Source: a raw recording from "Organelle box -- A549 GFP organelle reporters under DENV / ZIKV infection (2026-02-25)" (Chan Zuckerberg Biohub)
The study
Live A549 human lung adenocarcinoma cells, each well carrying one GFP-tagged organelle marker (EDC4, MAP1LC3B, NCLN, ATP1B3 or GOLGA2), were imaged in 3D every 6 h on a spinning-disk confocal in two uninfected wells, one Dengue-virus well and one Zika-virus well.

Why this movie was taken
It is one of 9 fields from the Dengue well (C2) with the MAP1LC3B marker, part of a collection for comparing organelle reporters across infection conditions; it was not chosen for what it shows. Left panel: GFP-tagged MAP1LC3B, a marker for autophagosomes, as a maximum projection that may not span the full cell depth, shown with gamma 0.7 and fixed contrast; the brightest parts can saturate. Right panel: label-free phase of the same field, one plane, reconstructed from brightfield. Scale 0.352 µm per pixel. Four frames, at 0, 6, 12 and 18 h after the first; filming began a few hours after virus was added, dose not given. No channel shows which cells are infected. Cells can move, divide or detach unseen between frames. Bleaching, drift and focus are uncorrected, and fields may overlap.

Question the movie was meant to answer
Do the distribution and brightness of GFP-MAP1LC3B, and the cells' shape and number, change over 18 h in a Dengue-exposed well, and if so how?

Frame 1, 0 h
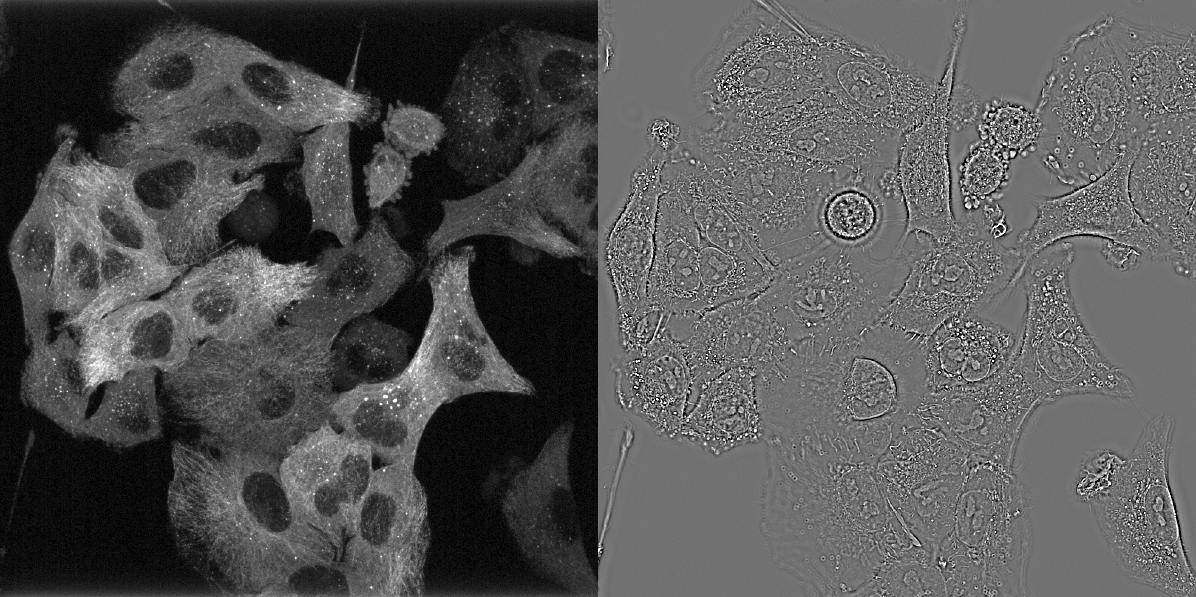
These A549 lung epithelial cells carry GFP-MAP1LC3B (LC3B), which reports the early steps of autophagy. Unlipidated LC3B is spread through the cytoplasm. When a cell builds an autophagosome, LC3B is conjugated to phosphatidylethanolamine and concentrates on the membrane as a punctum, until fusion with lysosomes degrades the contents. Puncta number therefore reflects a balance: more puncta can mean faster formation or blocked clearance. Dengue virus replicates on remodelled ER, and in other cell systems it alters autophagy and lipid-droplet turnover; the time course asks whether that balance, or cell survival, shifts here.

A few hours after virus addition, most cells are spread and attached in loose islands, with LC3B mainly diffuse and largely excluded from nuclei. Several cells also show fine LC3B fibres fanning toward their edges, probably microtubules, to which this protein is known to bind. Most cells hold scattered small puncta, consistent with basal autophagy, but one has a cluster of large, bright bodies beside its nucleus, perhaps enlarged autophagic vacuoles or aggregates. Overall brightness differs among neighbours, probably from unequal reporter expression. One dim rounded cell and two compact, blebbing cells could be dividing or dying. None of this identifies infected cells.

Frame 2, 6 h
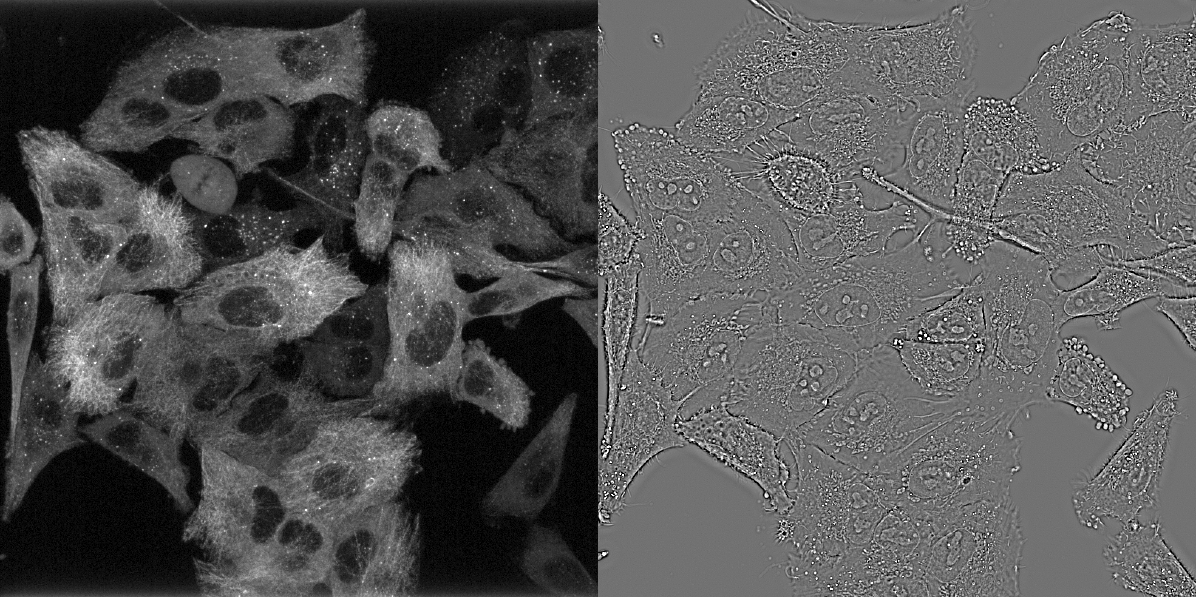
The population is still proliferating and rearranging, with no field-wide sign of autophagosome build-up or cell loss. One rounded cell is in mitosis, probably metaphase: LC3B fills the whole cell now that no nucleus excludes it, the aligned chromosomes leave a dark central bar, and retraction fibres still tether the cell to the dish. It holds few puncta; autophagosome synthesis is reported to be repressed in mitosis in other cells, although LC3 puncta alone are a weak readout of this [PMC7138195].

The dim rounded cell has gone, and two equally dim, nucleated cells flank its former place, so it had probably been dividing. Both carry many clear puncta beside their nuclei, perhaps because autophagy has resumed. A compact dim cell nearby has also been replaced by two small adjoining cells, probably daughters, with few puncta. The two blebbing cells appear to be the partly spread, nucleated pair now in the same area, so they were more likely respreading after division than dying. Another nucleated cell now blebs at a free edge.

LC3B fibres still fan toward the edges of bright cells. The large LC3B bodies are no longer evident; they may have been degraded or dispersed, or their cell may have moved. Infection effects remain unresolved.

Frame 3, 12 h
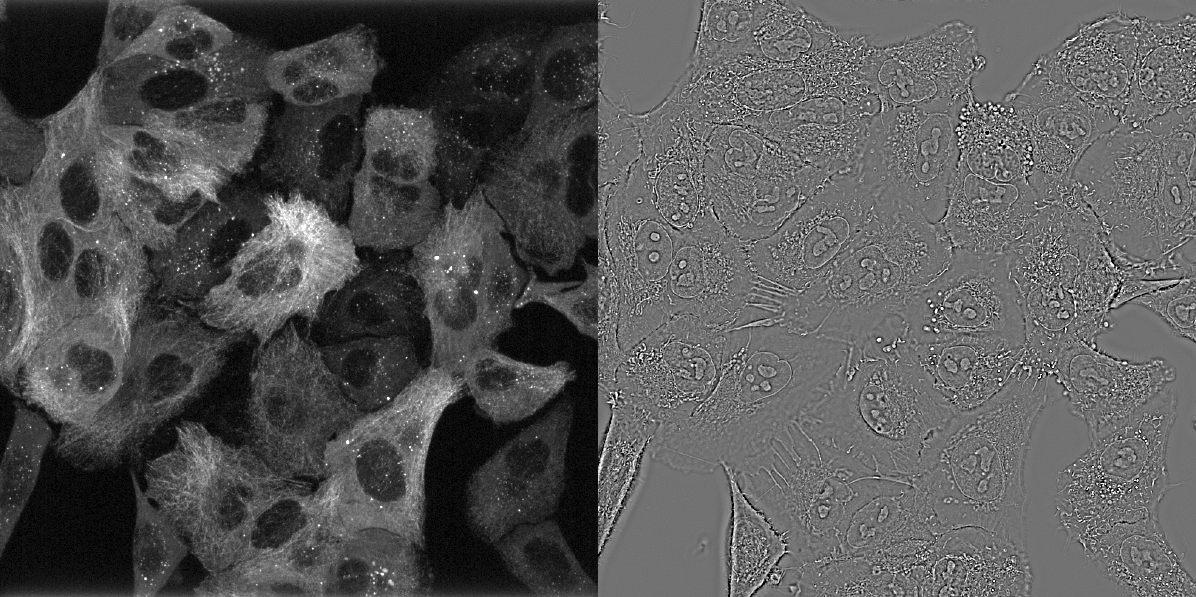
The cells keep migrating and spreading, now covering about 86% of the field against 78% six hours earlier, while autophagosome load still varies cell by cell rather than rising across the field. No cell is now rounded. The metaphase cell has probably finished dividing, but its daughters cannot be traced with confidence across the 6 h gap.

The two dim, adjoining cells have spread to nearly twice their area with a clear border between them, consistent with their being daughters. The lower one now holds more LC3B puncta beside its nucleus, perhaps as autophagy resumes after division. A dim cell beside the brightest fibrous cell, probably born from the rounded cell of 0 h, keeps its many puncta, so its load has persisted rather than flickered. The formerly blebbing pair is broader and still nucleated, which supports respreading over death, although one cell keeps many refractile granules or surface blebs.

The brightest fibrous cell has changed from elongated to broad and turned its fringed edge, probably repolarising; its area is little changed while its LC3B signal is brighter, from more reporter or a thicker cell. A few cells carry larger, brighter puncta, which could mean autophagosome formation, slow clearance or aggregates. With infected cells unmarked, none of this can be assigned to Dengue.

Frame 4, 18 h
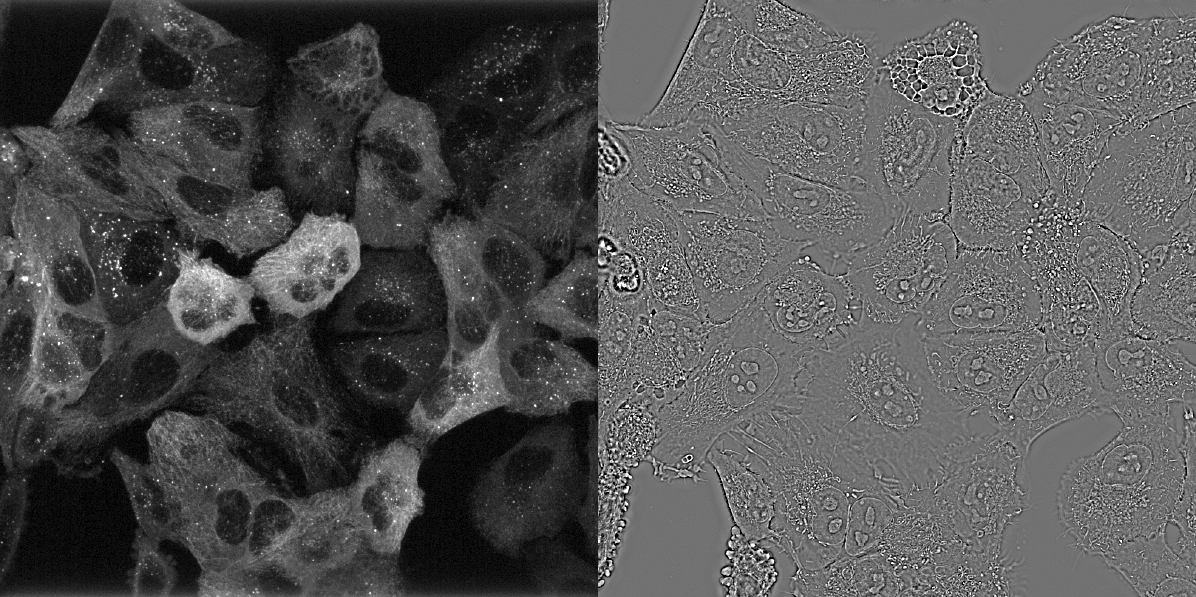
One cell has become packed with large vacuoles, while autophagic load has risen in a subset of cells rather than uniformly. At the upper free edge, a cell that was not vacuolated at 12 h now has phase-clear compartments around its nucleus, squeezing LC3B-containing cytoplasm into a mesh. With no obvious bright LC3B rims, swollen endolysosomes or dilated ER seem likelier than giant autophagosomes. Zika can cause vacuolation with ER dilation in other cells [PMC7508361], but nothing here ties this one to Dengue.

The brightest fibrous cell has probably divided: two equally bright, compact cells now touch where it lay, with mitosis itself unseen.

Bright compact puncta are about 40% more numerous than at 12 h with cell cover unchanged, concentrated in several cells, both dim and bright, some of which moved in at the margins. The clearest is the dim neighbour of the bright pair: already rich in puncta, it now holds about twice as many and brighter ones, indicating faster formation or slower clearance. The dim adjoining pair also holds more puncta, mainly in the upper cell; in the lower one the gain only keeps pace with its spreading. The formerly granular, blebbing cell looks smoother, supporting recovery. Highly refractile bodies, probably dying or detached cells, and compact blebbing cells now lie at the field margins. Several other cells have dimmed, possibly through thinning or bleaching.

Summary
A549 cells keep GFP-MAP1LC3B (LC3B) in a diffuse cytoplasmic pool and concentrate its lipidated form on autophagosomes, seen as puncta, until lysosomal fusion clears it. Puncta number therefore balances formation against clearance. At 0 h most cells were spread, with diffuse LC3B, sparse puncta and, in several, fine fibres; one cell held large perinuclear bodies, not evident at 6 h. The population went on cycling: by 6 h a dim rounded cell and a dim compact cell had each probably given two daughters, and a metaphase-like cell was tethered by retraction fibres. A blebbing pair respread from 6 to 12 h, which argues against death. By 12 h the islands had spread, and the brightest fibrous cell had broadened and brightened; at 18 h two equally bright, touching cells lay there, probably its daughters. Bright puncta became more numerous in a subset of cells by 18 h, while one cell at a free edge filled with vacuoles. A few refractile bodies and compact blebbing cells also appeared at the field margins, and could be dying, stressed or, for the blebbing ones, respreading.

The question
The movie answers this partly. LC3B distribution changes in individual cells: a dim cell, probably born from the rounded cell of 0 h, is already rich in puncta at 6 and 12 h and has about twice as many at 18 h. Across the field, bright compact puncta hold steady to 12 h and then rise about 40%, but unevenly, with cells moving in and out. Average LC3B signal over cell-covered area falls by about a quarter from 0 to 18 h; thinning, bleaching and turnover of cells in view could explain that. Shapes change through migration, division and respreading, and one cell vacuolates (18 h). Cells cover about 72% of the field at 0 h and 87% at 18 h, so there is no mass loss; spreading and border crossing prevent a true growth count. Whether Dengue causes any of this is not answered, because infected cells are unmarked. In companion fields, dim cells rich in large puncta also occur without virus, so that pattern is not specific to infection. A similarly vacuolated cell appears at 18 h in a second Dengue field, whereas none was evident at 18 h in three uninfected fields, too few for a causal claim.

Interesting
1. A single cell vacuolated between 12 and 18 h, with LC3B-containing cytoplasm squeezed between phase-clear compartments. The vacuolation is clear, and a like cell in another Dengue field makes it worth following; its origin is not known. Swollen endolysosomes, macropinosomes or dilated ER are possible. LAMP1 and ER markers, dextran uptake and viral NS3 or dsRNA staining, compared across many uninfected fields, would separate these and test a link to infection.

2. LC3B puncta are most conspicuous in some dim cells, including both probable daughters of the rounded cell at 6 h, while the other dim sister pair starts with few. Sisters might share an autophagic state, or a weak diffuse pool might simply make puncta easier to see. I am moderately sure of the pattern and unsure of its cause. Lineage tracking at short intervals, bafilomycin and a lipidation-defective LC3B G120A reporter would test it.

3. LC3B fibres fan toward the edges of many cells, throughout the movie, and occur in uninfected fields too. They probably follow microtubules, perhaps promoted by overexpression. I am fairly confident of the fibres, less so of their identity. Live tubulin labelling, nocodazole and endogenous LC3B staining would test this.

